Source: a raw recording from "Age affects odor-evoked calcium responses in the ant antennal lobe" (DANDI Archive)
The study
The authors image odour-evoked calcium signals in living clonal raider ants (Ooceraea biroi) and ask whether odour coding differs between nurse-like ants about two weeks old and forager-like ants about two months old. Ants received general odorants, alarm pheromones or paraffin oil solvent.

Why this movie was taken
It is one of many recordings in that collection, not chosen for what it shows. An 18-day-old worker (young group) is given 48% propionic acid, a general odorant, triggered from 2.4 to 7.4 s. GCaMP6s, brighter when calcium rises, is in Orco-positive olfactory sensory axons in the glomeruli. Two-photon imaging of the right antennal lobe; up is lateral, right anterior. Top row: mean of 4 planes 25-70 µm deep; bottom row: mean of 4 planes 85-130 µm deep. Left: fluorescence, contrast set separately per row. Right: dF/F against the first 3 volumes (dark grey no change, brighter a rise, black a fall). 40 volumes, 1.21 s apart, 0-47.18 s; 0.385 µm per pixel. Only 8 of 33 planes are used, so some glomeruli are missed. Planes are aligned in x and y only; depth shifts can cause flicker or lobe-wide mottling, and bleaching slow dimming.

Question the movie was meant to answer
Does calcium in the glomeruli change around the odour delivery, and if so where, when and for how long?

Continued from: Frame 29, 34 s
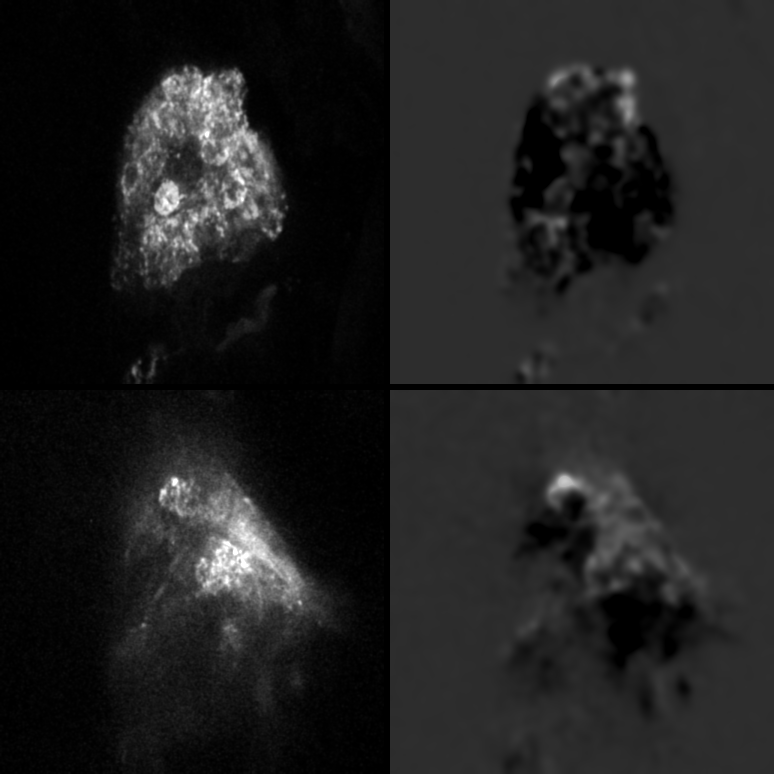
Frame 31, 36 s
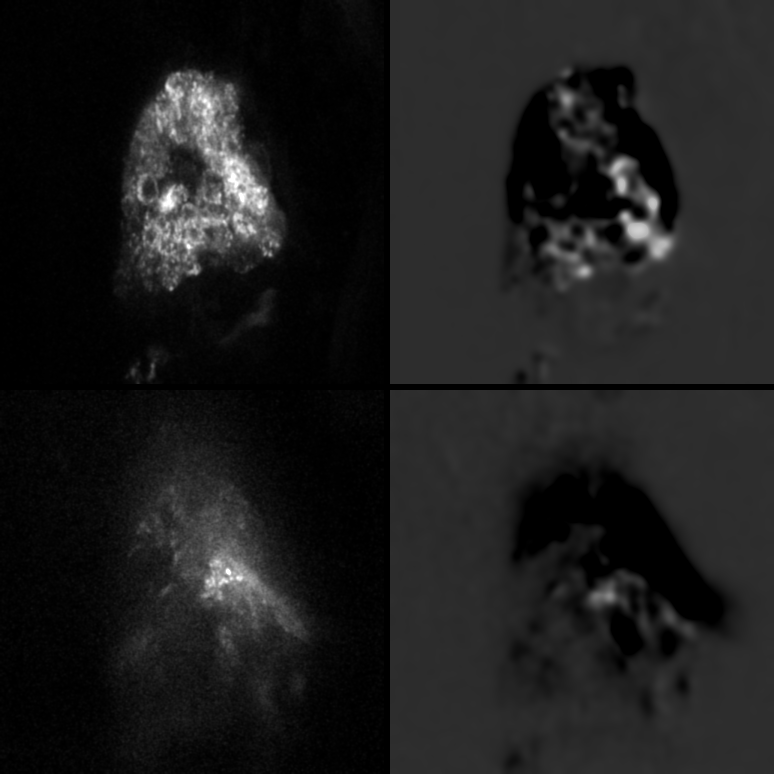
The antennal lobe holds still from 34 to 35 s, then is displaced again within one volume, about 29 s after propionic acid delivery ended. This repeats the 7 and 33 s excursions but goes further in the deep planes: the lateral cluster, which kept a bright cap at 33 s, now almost disappears, and the lateral and anterior-lateral neuropil turns black. The central cluster shrinks to a few bright puncta. The planes probably now cut deeper, dimmer tissue, perhaps because a body movement pushed the brain, though the ant's behaviour is not visible.

In the shallow planes, the lobe narrows inside a black margin, the posterior oval glomerulus breaks up, and a ring-shaped glomerulus appears behind it. Anterior and medial glomeruli brighten strongly. Some calcium entry cannot be excluded, but such gains beside sharp losses, with redrawn anatomy and no odour, fit re-sectioned terminals. That further weakens the anterior rise at 7 s as a propionic acid response.

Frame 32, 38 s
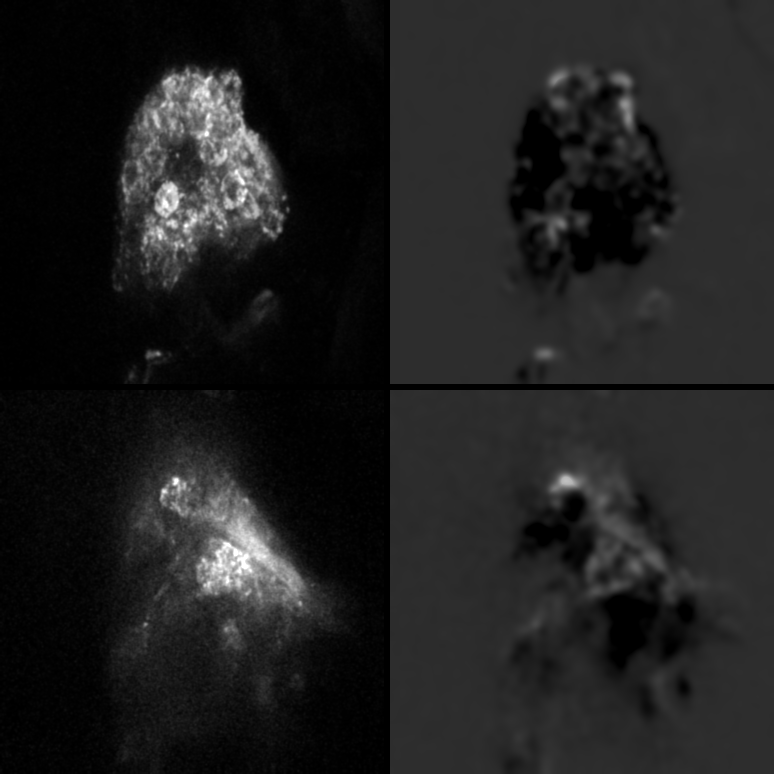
The antennal lobe rebounds within one volume, about 30 s after propionic acid delivery ended, and sensory terminals that had vanished reappear. In the deep planes, the lateral cluster returns as a granular ring with a bright lateral cap, the central cluster refills from a few puncta to a broad patch, and streaked neuropil, perhaps incoming axons, runs along the anterior-lateral edge, where the black margin largely clears. Such a return of whole structures fits tissue moving back into view better than several glomeruli being activated together without odour. Because displacement alone can erase and restore the lateral cluster, its modest rise around the odour is weak evidence of a response.

In the shallow planes, the posterior oval and anterior ring-shaped glomeruli are crisp again, and the anterior-medial glomeruli drop back to about 37% below baseline. That is no overshoot of cleared calcium: it is the level they held just before the jump. The lobe has returned almost exactly to its 35 s position, so the slow loss seen since the odour survives the excursion and is largely independent of it.

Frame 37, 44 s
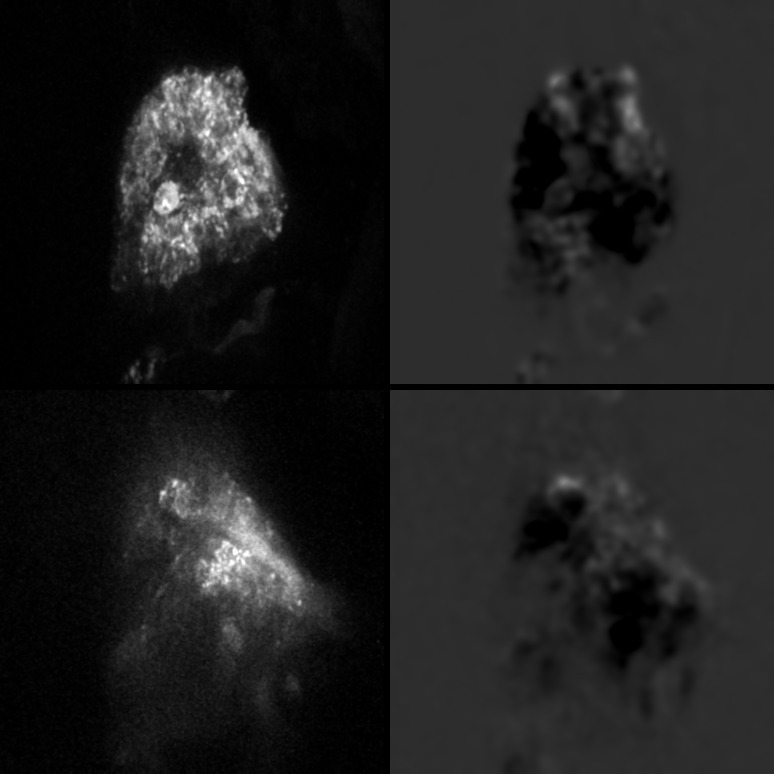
The antennal lobe makes no further large jump over about 6 s, and the axon terminals level off short of full recovery, with no new calcium rise in any glomerulus. Some 36 s after propionic acid delivery ended, the shallow mean holds about 15% below baseline, roughly half of its earlier deficit. Recovery is uneven: the neuropil along the anterior margin, once about half its baseline brightness, is nearly back, while the anterior-medial and posterior-lateral terminals remain far below. Lasting suppression in some channels, bleaching and a residual depth offset could each hold the rest down.

In the deep planes, the modest rise over the central cluster and its anterior-lateral neuropil wanes, mainly after 40 s, as the dark zone medial to the cluster encroaches on it. A decline over seconds could resemble calcium clearing after activity, but this one followed an abrupt displacement, and the cluster also becomes patchier, so slow tissue relaxation is likelier. The lateral cluster keeps a weakening cap beside a core still about a quarter below baseline.

The anterior ring-shaped glomerulus blurs and the medial strand changes length, so small depth shifts continue. The shallow anterior-lateral edge fades but stays bright; a similar patch develops in the repeat propionic acid recording, so it may be a displacement that follows this odour.

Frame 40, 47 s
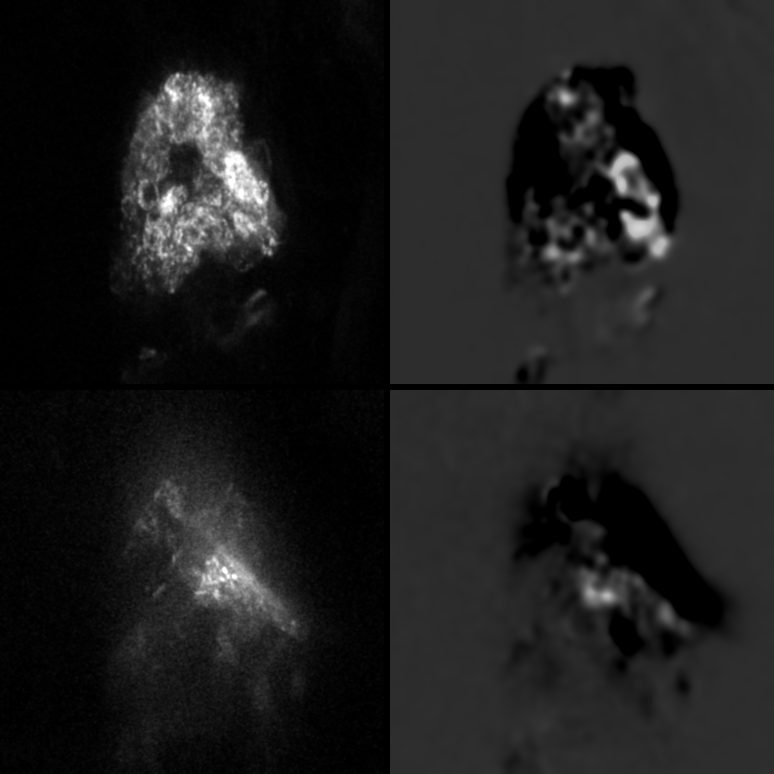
The antennal lobe is displaced once more in the final volume, about 40 s after propionic acid delivery ended, after holding almost still from 44 to 46 s. In the shallow planes, the posterior oval glomerulus breaks up beside a newly visible ring-shaped one, the gap without labelled terminals sharpens and the lateral margin turns black, much as at 36 s. Anterior glomeruli that read dark or near baseline at 46 s now rise strongly. Calcium entry could be that fast, but the redrawn anatomy and absent odour favour brighter terminals moving into the planes.

In the deep planes, the lateral cluster loses its bright cap and the anterior-lateral margin turns black. The central cluster shrinks again, losing about a quarter of its signal, and only tissue along its posterior-medial border brightens. The view so closely repeats that at 36 s that the lobe is probably being pushed along the same path.

Overall, no glomerulus shows a rise clearly tied to the odour. The clearest odour-linked change is a broad loss of terminal signal that began during delivery, bottomed out near 19 s and partly recovered. Weak, brief or unsampled rises cannot be excluded.

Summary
Orco-positive sensory neurons carry odour signals from the antenna into glomeruli, where their axon terminals contact projection and local neurons. Odour-driven spikes would admit calcium there and brighten GCaMP6s; silenced neurons would dim it. At 0-2 s the terminals were at rest, with small movements already visible at the lobe's edge.

During odour delivery (2.4-7.4 s), the deep lateral cluster brightened along its lateral side from about 4 s while the lobe was moving, and the shallow terminals began to dim by 6 s. The dimming deepened after the odour to about 28% below baseline near 19 s, then recovered to about 15% below by 38 s. The deep lateral cluster's core fell to about 55% of baseline by 21 s and partly refilled. Abrupt displacements at 7, 33, 36 and 47 s redrew the glomeruli; the first three reversed within one volume, and the movie ends at the last.

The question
The movie shows no calcium rise that can be tied to propionic acid, but it does show a broad fall in terminal signal that probably follows the odour: start about 6 s, trough 16-22 s, partial recovery by 38 s. A second propionic acid recording from this ant repeats its time course and spatial pattern, and two other ants give similar falls in the shallow planes (about 21-26%). Two alarm pheromone recordings, one from this ant, lose only about 10% there by the same time and do not recover. Bleaching therefore cannot explain most of it. The movie cannot tell lowered calcium from acid quenching of the sensor or a displacement the acid provokes, and no solvent control was compared.

The deep lateral cluster's bright edge (4-11 s) is a poor candidate for excitation: in the repeat it was not clearly brighter until after the odour, it also brightened with the alarm pheromone, and it vanished and returned with displacement (36-38 s). The anterior shallow rise at 7 s recurred with each later jump, so movement is likelier than odour. With the pheromone, a small deep medial glomerulus in this ant did brighten strongly as a filled spot, so such a rise would have been visible here; instead it dimmed. In flies, acids are typically detected by ionotropic receptors (PMC9020824), so neurons without Orco might respond unseen.

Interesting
1. The fall is uneven. Anterior-medial shallow terminals and the deep lateral core lost nearly half their signal, while the shallow posterior oval glomerulus stayed at or up to 10% above baseline until 22 s. In flies, odours can inhibit sensory neurons by closing receptor channels open at rest (PMC5676773), so this may be receptor-specific inhibition. Confidence is moderate that the pattern follows the odour, low for its cause. Solvent and dilute-acid trials, with a calcium-insensitive red protein and a pH sensor in the same axons, would separate the explanations.

2. Anterior shallow glomeruli brightened with each large displacement (7, 33, 36, 47 s). The views at 7 and 33 s resemble each other, and those at 36 and 47 s nearly match, so the lobe seems to be pushed along a repeatable path. Re-sectioning is likeliest; calcium entry linked to the ant's own movement is a low-confidence alternative. Full-volume alignment with video of the ant would test this.

3. The strands medial to the lobe cycled in shape about every three volumes at 10-17 s, suggesting muscle, gut or haemolymph pumping. Confidence is low, because slow sampling could alias a faster rhythm and the pattern did not last. Fast single-plane imaging with simultaneous body video could identify the source.

